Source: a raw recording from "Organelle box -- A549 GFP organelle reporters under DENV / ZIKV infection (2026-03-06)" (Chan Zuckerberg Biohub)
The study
Live human A549 lung adenocarcinoma cells, each well carrying one GFP-tagged organelle marker, were imaged in 3D every 6 h on a spinning-disk confocal in Dengue-infected, Zika-infected and two uninfected replicate wells. The collection allows organelles and cell appearance to be compared across these conditions.

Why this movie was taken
It is one uninfected control field (well A6) for the PEX3 marker; the record has 17 control fields (wells A6, B6), 9 Dengue and 8 Zika fields with this marker. Left: GFP-PEX3, marking peroxisomes, as a maximum projection that may not span the whole cell depth, shown with gamma 0.7 and fixed contrast; the brightest parts can saturate. Right: label-free phase of the same field, one plane, reconstructed from brightfield. Scale 0.353 µm per pixel. Only 4 frames, at 0, 6, 12 and 18 h after the first frame; in the infected wells, virus had been added a few hours before filming. Cells can move, divide or detach unseen between frames. Bleaching, drift and focus are not corrected. The field was not chosen for what it shows and may be uneventful.

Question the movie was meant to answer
Without virus, do the amount, brightness and distribution of the peroxisome signal, and the number, shape and spread of the cells, change over 18 h, and if so how?

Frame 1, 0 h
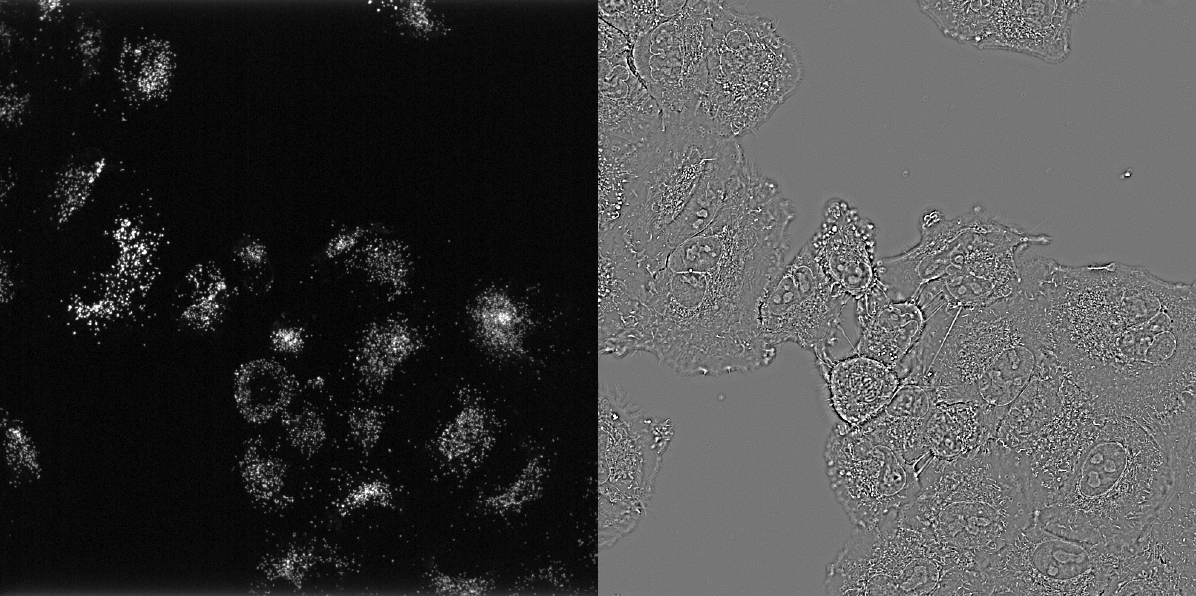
These are A549 lung epithelial cells, and GFP-PEX3 marks their peroxisomes, the small organelles that oxidise very-long-chain fatty acids, handle hydrogen peroxide and help make ether lipids. PEX3 sits in the peroxisomal membrane and docks PEX19, which delivers newly made membrane proteins, so the signal reports organelle membrane rather than metabolic activity. Peroxisome number reflects growth and division against pexophagy, and microtubules help position them. Peroxisomes also carry the antiviral adaptor MAVS. In other work flavivirus capsid proteins bind PEX19 and lower peroxisome abundance, although for Zika capsid the loss does not need that binding (PMC8874546). This uninfected field shows how much peroxisomes and cells change without virus.

At the start, most cells are spread and attached in islands with free substrate between them, and most nuclei show clear nucleoli. Nearly all of the signal is discrete puncta, with little diffuse haze, consistent with PEX3 residing on peroxisomes. They gather around nuclei and thin out toward flat margins. Cells differ: one broad cell, apparently with two nuclei, holds puncta nearly twice as bright as elsewhere, though not measurably wider, in a crescent beside them, possibly from higher expression. A compact, rounded cell is most likely in mitosis: it shows no nuclear outline or nucleoli but short thread-like bodies, probably condensed chromosomes, and its peroxisomes ring a cleared centre about 11 µm across. A nearby cell with a blebbed edge has few, dim puncta; it may be stressed, or spreading again after rounding.

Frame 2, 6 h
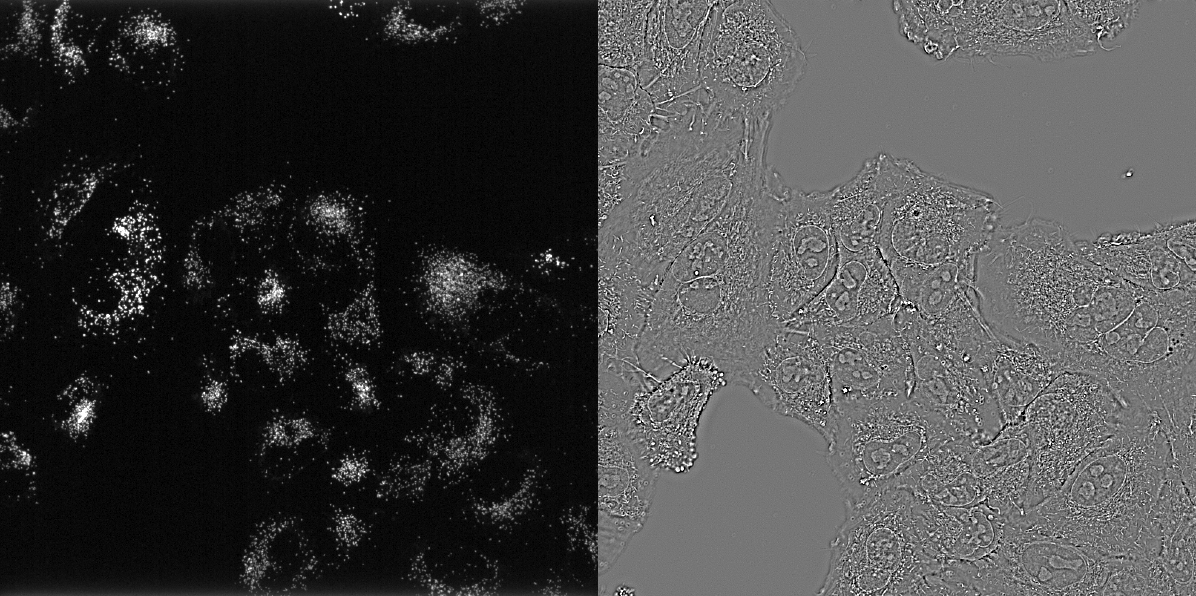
Over these 6 h the cells mainly spread and moved together, while their peroxisome population kept its character. The narrow chain of cells that linked the two central islands has filled out into a flat sheet, and bare substrate falls from about 37% to 27% of the field. Where the rounded, probably mitotic cell stood, two flat cells now lie side by side with complete nuclei and nucleoli, so they may be its daughters. Cells this mobile could also have moved in, and 6 h is too long to tell. The blebbed cell is no longer recognisable; it may have flattened, divided, moved or detached. A ruffled, granular cell with a compact, bright peroxisome cluster now occupies formerly bare substrate beside the left island, probably having crawled in, which needs only a few µm per hour.

GFP-PEX3 remains punctate with little haze, and the density of puncta over cell-covered area is similar, so there is no sign of peroxisome loss or of PEX3 mislocalising. The broad, apparently binucleate cell still holds its unusually bright puncta in a crescent, suggesting a lasting cell-specific difference. Elsewhere, peroxisomes form tight juxtanuclear clusters or wider arcs, probably following microtubules and each cell's changing shape and thickness.

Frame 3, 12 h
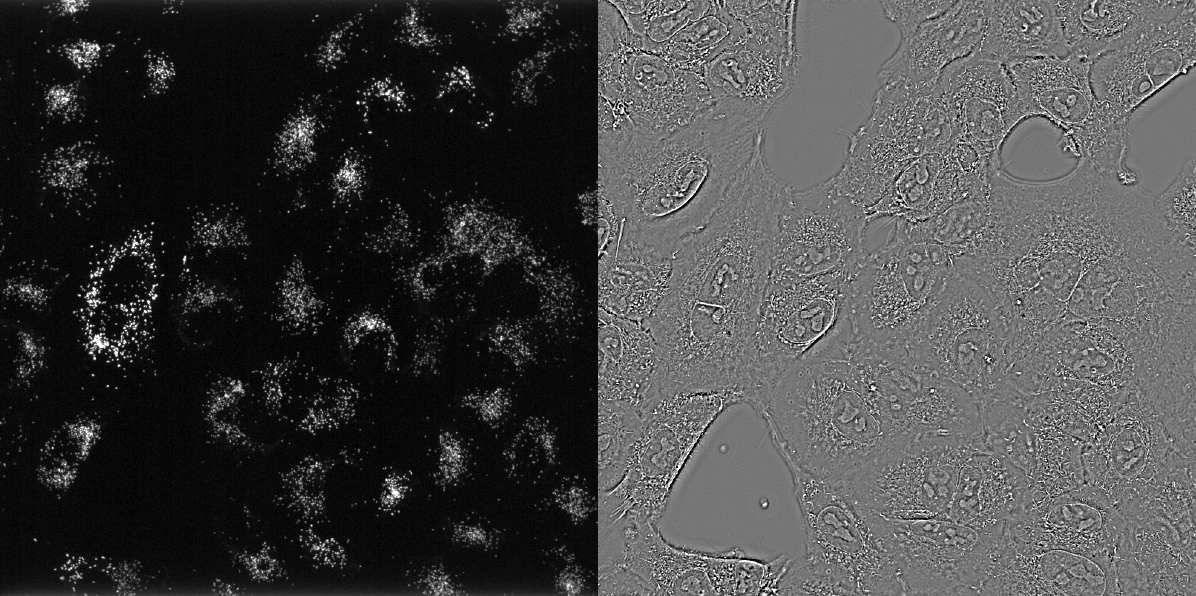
Over this interval the cells turned separate islands into a nearly continuous sheet, and bare substrate falls from about 27% to 9% of the field. The upper island has met the central one, and much of the bare substrate between them is now covered by flat cells. More nuclei and peroxisome clusters fill the field, so cell number here has risen. Immigration, division or both could explain this; no clear mitosis is caught in this frame. The remaining gaps have smooth, concave borders, including a small round one, probably because cells bridging them pull under tension, perhaps through actomyosin at the free edge.

Peroxisomes moved with the changing cell shapes but remain abundant and punctate. In the binucleate cell, the bright crescent has become an elongated ring around both nuclei, and its puncta remain unusually bright while its total signal is almost unchanged, strengthening the case for a lasting cell-specific difference. On the right, a dense cluster has given way to a broader spread with arcs beside nuclei, probably through microtubule-based repositioning and cell flattening, although cell rearrangement could contribute. GFP-PEX3 shows no sign of general loss without virus.

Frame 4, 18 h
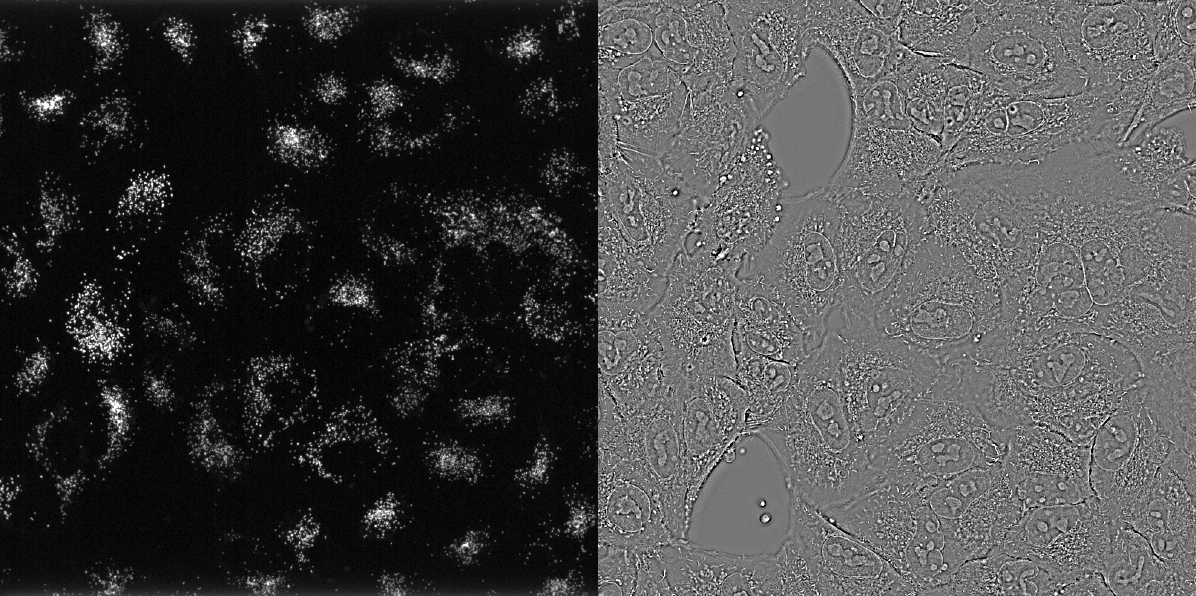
The cells have nearly completed the sheet: the small round gap has closed, the larger gaps have narrowed so that about 4% of the field is bare, and their smooth, curved borders still suggest tension at the free edge. Closer packing and more nuclei suggest continued proliferation, immigration or both.

The cell with unusually bright peroxisomes appears to have given rise to two. Its ring is now two bright groups associated with separate cells, each showing one nucleus, with only sparse puncta between. Together the groups carry about the signal the ring held at 12 h, split roughly 30:70, as expected if one peroxisome pool was shared out. Division is a plausible explanation, and in other mammalian cells peroxisomes are distributed to daughters from around the spindle poles (PMC2633614). However, this cell was not seen in mitosis, and the earlier "binucleate" cell may already have been two closely apposed cells. Its individual puncta keep their brightness and apparent size but sit more tightly packed, so nothing points to fission. The upper cell, bordering a gap, carries many rounded vesicles or blebs, possibly from retraction, stress or spreading after division.

Elsewhere, clusters and perinuclear arcs rearrange with cell shape. Over 18 h without virus, GFP-PEX3 stays abundant and punctate; the main changes are crowding and redistribution, not general peroxisome loss.

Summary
A549 cells spread, migrate and probably proliferate while keeping peroxisomes as many separate organelles, positioned around nuclei probably by microtubules. GFP-PEX3, a membrane protein needed for peroxisome assembly, shows where that population sits.

At 0 h the cells form islands separated by bare substrate, with peroxisomes gathered near nuclei and sparse at flat margins; one rounded cell is most likely in mitosis, its peroxisomes ringing what look like condensed chromosomes. By 6 h the narrow link between the central islands has filled out into a sheet, and two flat, nucleated cells, possibly daughters, occupy the rounded cell's place. By 12 h the upper island has met the central one, leaving gaps with smooth, concave borders that suggest tension. By 18 h the sheet is nearly continuous, the small round gap has closed and the cells are more crowded. Division and immigration could both contribute.

Peroxisomes shift between compact clusters, arcs and rings as cells change shape, but stay punctate throughout. One apparently binucleate cell keeps unusually bright peroxisomes from 0 to 12 h; at 18 h two bright groups lie near its former position.

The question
The movie answers this partly. Cells go from islands to a near-continuous sheet: cover rises from about 63% to 73%, 91% and 96% of the field, fastest from 6 to 12 h, and a hand count of nuclei rises from just under 30 to about 50. Total peroxisome signal rises by about half and detected puncta by about 70%, largely because more cells occupy the field: signal per covered area stays nearly constant. Individual puncta show no marked general change in brightness or size, and all four frames lack a strong diffuse haze. Two other uninfected fields, one from the same well and one from another, also gain cover and puncta. Peroxisome arrangement changes locally, most clearly in the binucleate cell and the large nuclear cluster on the right (6 to 12 h). Amount per cell was not measured, because cell borders are unclear and crowded puncta merge; one projected field at 6 h intervals cannot separate turnover, division and migration.

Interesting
1. Bright peroxisomes persist in one cell (0 to 12 h), then two bright groups appear nearby with about the same combined signal, split roughly 30:70. The puncta are nearly twice as bright as elsewhere but not measurably wider, which favours more GFP-PEX3 per organelle, for example high expression, though differences below the resolution limit would be missed. Persistence is fairly secure; inheritance is plausible but unproven. Filming every 10 min with a nuclear label, then staining PMP70, would test it.

2. On the right, several nuclei lie close together, and a dense peroxisome cluster (0 and 6 h) opens into broad arcs by 12 h that remain at 18 h. This may be one multinucleate cell with a shared microtubule centre that later reorganised, or neighbouring cells that spread. Confidence is low. Membrane, centrosome and microtubule labels would distinguish these, with nocodazole testing microtubule dependence.

3. Gaps acquire smooth, concave edges and shrink, and the small one closes between 12 and 18 h. Shape and closure are clear. In other epithelia concave edges favour purse-string contraction and convex edges crawling (PMC12527913), but an actomyosin cable here is a guess, since crawling could also close them. Actin and myosin imaging, laser cuts at the edge and blebbistatin would test it.

